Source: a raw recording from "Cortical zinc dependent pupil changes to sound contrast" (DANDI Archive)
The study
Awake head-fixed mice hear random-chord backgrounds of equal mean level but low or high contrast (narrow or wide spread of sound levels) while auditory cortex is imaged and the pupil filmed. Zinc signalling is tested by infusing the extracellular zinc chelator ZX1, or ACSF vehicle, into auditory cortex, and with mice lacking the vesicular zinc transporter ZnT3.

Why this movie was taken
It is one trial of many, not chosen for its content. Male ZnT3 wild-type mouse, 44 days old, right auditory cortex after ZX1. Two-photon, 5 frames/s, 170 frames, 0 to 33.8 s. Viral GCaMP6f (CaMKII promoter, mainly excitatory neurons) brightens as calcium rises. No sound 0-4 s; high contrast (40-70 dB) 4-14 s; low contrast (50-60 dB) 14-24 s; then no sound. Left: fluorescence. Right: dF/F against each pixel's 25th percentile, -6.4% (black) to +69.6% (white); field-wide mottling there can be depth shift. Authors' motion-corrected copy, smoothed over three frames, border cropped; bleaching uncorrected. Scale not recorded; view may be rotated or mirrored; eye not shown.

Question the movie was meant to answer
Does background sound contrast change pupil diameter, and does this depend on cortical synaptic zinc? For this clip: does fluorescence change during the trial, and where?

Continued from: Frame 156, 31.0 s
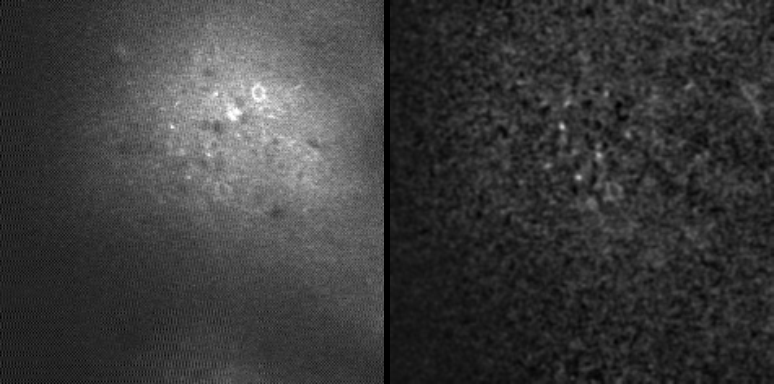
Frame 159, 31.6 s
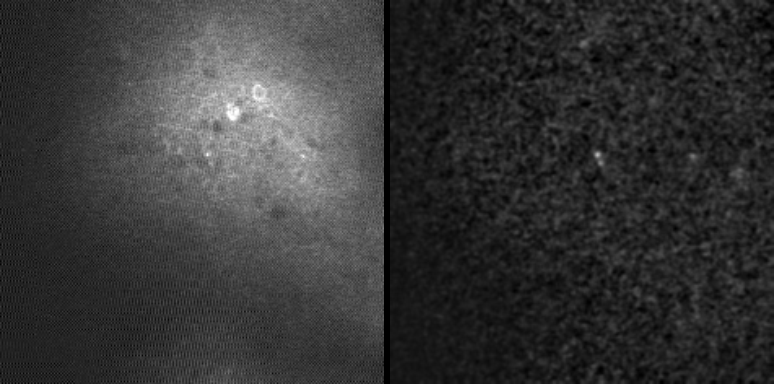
The excitatory network comes down from a brief shared calcium rise as the tissue shifts back, leaving one small neuronal site lit in the silence. Neuropil dF/F peaks at about 8 to 9% at 31.2 s and falls to under 5% by 31.6 s. The ring-like profile breaks up by 31.2 s, the scattered spots mostly fade by 31.6 s and the brighter soma becomes more compact. The small sideways displacement at 31.0 s is reversed by 31.4 s, so both a return of focus and calcium clearance probably end this episode.

The remaining site behaves differently. It strengthens to about 31.4 s as its neighbours fade, resolves into two touching beads, and persists at 31.6 s in raw fluorescence too. It is probably a pair of axonal swellings or a short dendritic segment with local calcium entry, although it could simply be staying in focus. By 31.6 s a thin process beyond the second soma, with a bright point along it, appears in raw fluorescence; its dF/F rise is small, so refocusing is likely. Neither bright soma rises clearly above the surrounding neuropil.

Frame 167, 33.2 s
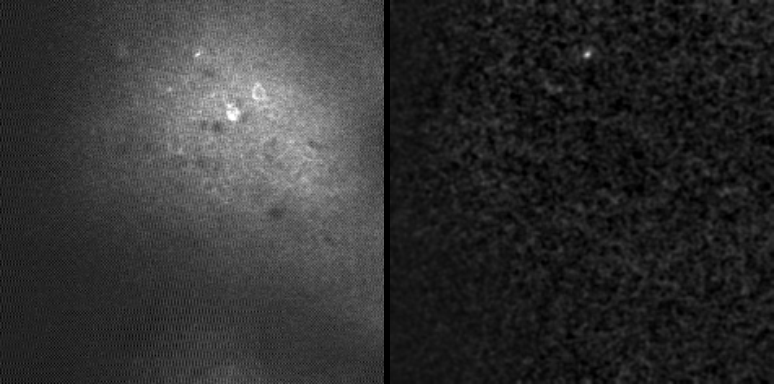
The excitatory network is mostly quiet in the silence, with one weak shared rise and small processes lighting up in turn. The two touching beads are nearly gone by 31.8 s. At 32.2 s a faint, cell-sized patch reappears, probably the strongly active neuron, which supports a depth shift in its apparent loss at 31.0 s.

Two short streaks, probably dendrites, and a spot just below the brighter soma then rise together, peak near 32.6 s and almost vanish by 33.0 s, while the neuropil makes a small rise of about 4% at 32.6 s. The spot lies opposite the short process that came and went with focus, and a site there has lit several times before. The tissue stays in place, so a brief dendritic calcium event during shared input is the likelier cause, although a slight change of focus could contribute.

A separate compact site far from this spot is faint at 32.6 s and bright at 33.0 to 33.2 s, in raw fluorescence too. It grows as the others fade, so local calcium entry in a dendrite or axonal swelling is plausible, but it could also be entering focus. Sound ended over eight seconds earlier, so spontaneous input is likelier than an offset response.

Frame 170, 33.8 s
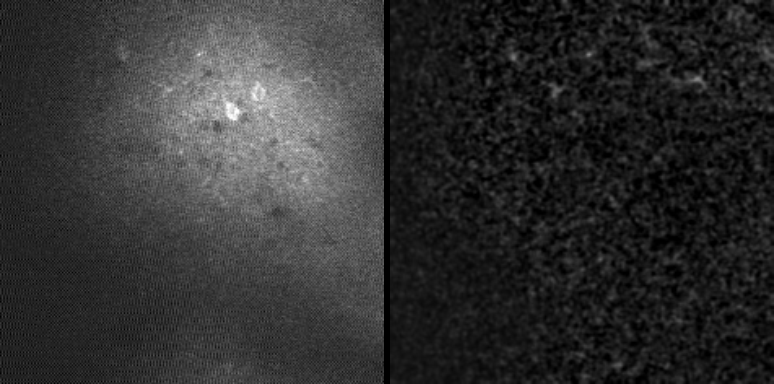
The last active site is recovering as the trial ends in silence, while other fine processes appear in its place. The compact site stays bright to 33.4 s, then dims through 33.8 s in raw fluorescence too, a decline that suits GCaMP6f as calcium is cleared. A forked segment beyond the second soma, probably dendrite, emerges at 33.6 s and sharpens by 33.8 s, where a small hooked process showed briefly near 19.8 s, while a short streak nearer the compact site becomes a small fork. The faint cell-sized patch, probably the strongly active neuron, also gains a little, so a small depth shift may help reveal them. The coarser final grain probably reflects fewer frames to smooth.

Across the trial, the neuropil rose together several times, in silence and during sound. One rise crested at 4.2 s, just after sound onset but starting before it; none followed the contrast switch or offset. Strong local signals came from scattered processes and one strongly active neuron. The recorded pupil dilated to 119% at 12-14 s, after the movement, returned to baseline by 24-26 s and reached 110% in the last two seconds. One ZX1 trial without a comparison cannot show zinc's role.

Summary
Excitatory neurons in auditory cortex turn synaptic input into spikes and dendritic events that admit calcium; GCaMP6f brightens, then fades as pumps and exchangers clear it. Here two kinds of activity overlapped. The neuropil rose and fell together several times, by about 12% at 0.2-0.4 s and 4.2 s, 8% at 11.0 s, 14% at 27.8 s and 8% at 31.2 s, with weaker rises at 13.4, 17.8 and 32.6 s. Single processes and one cell also lit up. A forked segment peaked at 3.8 s and a branched process at 6.8-7.0 s. The tissue clearly moved at 10.2-11.4 s, and the pupil then dilated. Low-contrast chords (14-24 s) were the quietest stretch until a distant neuron and its probable dendrites lit up from 23.0 s, before sound offset; its soma dimmed over several seconds. In the final silence, a branching arbor without a visible soma peaked at 27.8-28.0 s with the largest neuropil rise, and other processes followed near 30.0 s. The two bright somata never rose above their surroundings. Small focus changes probably revealed or hid some processes.

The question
The movie does not answer the zinc question: one ZX1 trial has no vehicle or ZnT3-knockout comparison. The eye is not shown, but the recorded pupil radius stayed at 99-101% of its pre-sound mean through 4-10 s of high contrast, rose to 105% and 119% over 10-14 s after the movement, and fell from 118% to 103% during low contrast. The dilation preceded the switch, so this trial cannot tie it to contrast. For the clip question, fluorescence does change, both across the neuropil and locally: in the distant neuron (23.0 s onward, faint by 33.8 s), in the arbor beyond the second bright soma (27.4-28.8 s) and in scattered small sites. A shared rise crests at 4.2 s, just after sound onset. It begins near 3.4 s and resembles rises in silence, so a sound response is possible but unproven; other trials suggest that the sound marks may run 0.2-0.4 s late. No shared rise follows the contrast switch (14.6-16.0 s) or offset (24-26.8 s). Unequal labelling and a single trial could hide weak responses.

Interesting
1. The distant neuron's soma stayed raised for over six seconds, with a pause in its decline at 25.4-25.8 s, while its long probable dendrite halved by about 24.2 s and was nearly gone by 24.8 s. This could mean a large burst, continued firing or slow somatic clearance. I am fairly sure of the somatic event, and moderately sure of the dendritic difference because the static cells stayed in place, though no join to the soma is visible. Cell-attached recording during multi-plane imaging would separate these.

2. The arbor's branches brightened together by 27.4-27.6 s and faded together, to a little under half by 28.8 s, suggesting back-propagating spikes or a dendritic spike, and the whole neuropil rose with them. I am moderately sure it was calcium. With zinc chelated, relieved NMDA receptors could contribute, but that is a guess. Volumetric imaging, with a calcium-insensitive second fluorophore and NMDA receptor block, with and without ZX1, would test it.

3. Shared neuropil rises came with movement once (11.0 s, followed by pupil dilation), but the largest (27.8 s) had no pupil dilation in its two-second means (97-98%), so arousal is not their only likely source. My confidence is moderate, because the pupil record is coarse and a small depth shift accompanied the 27.8 s rise. Face and whisker video, finer pupil timing and many trials aligned to sound onset would separate spontaneous, movement-related and sound-driven rises.

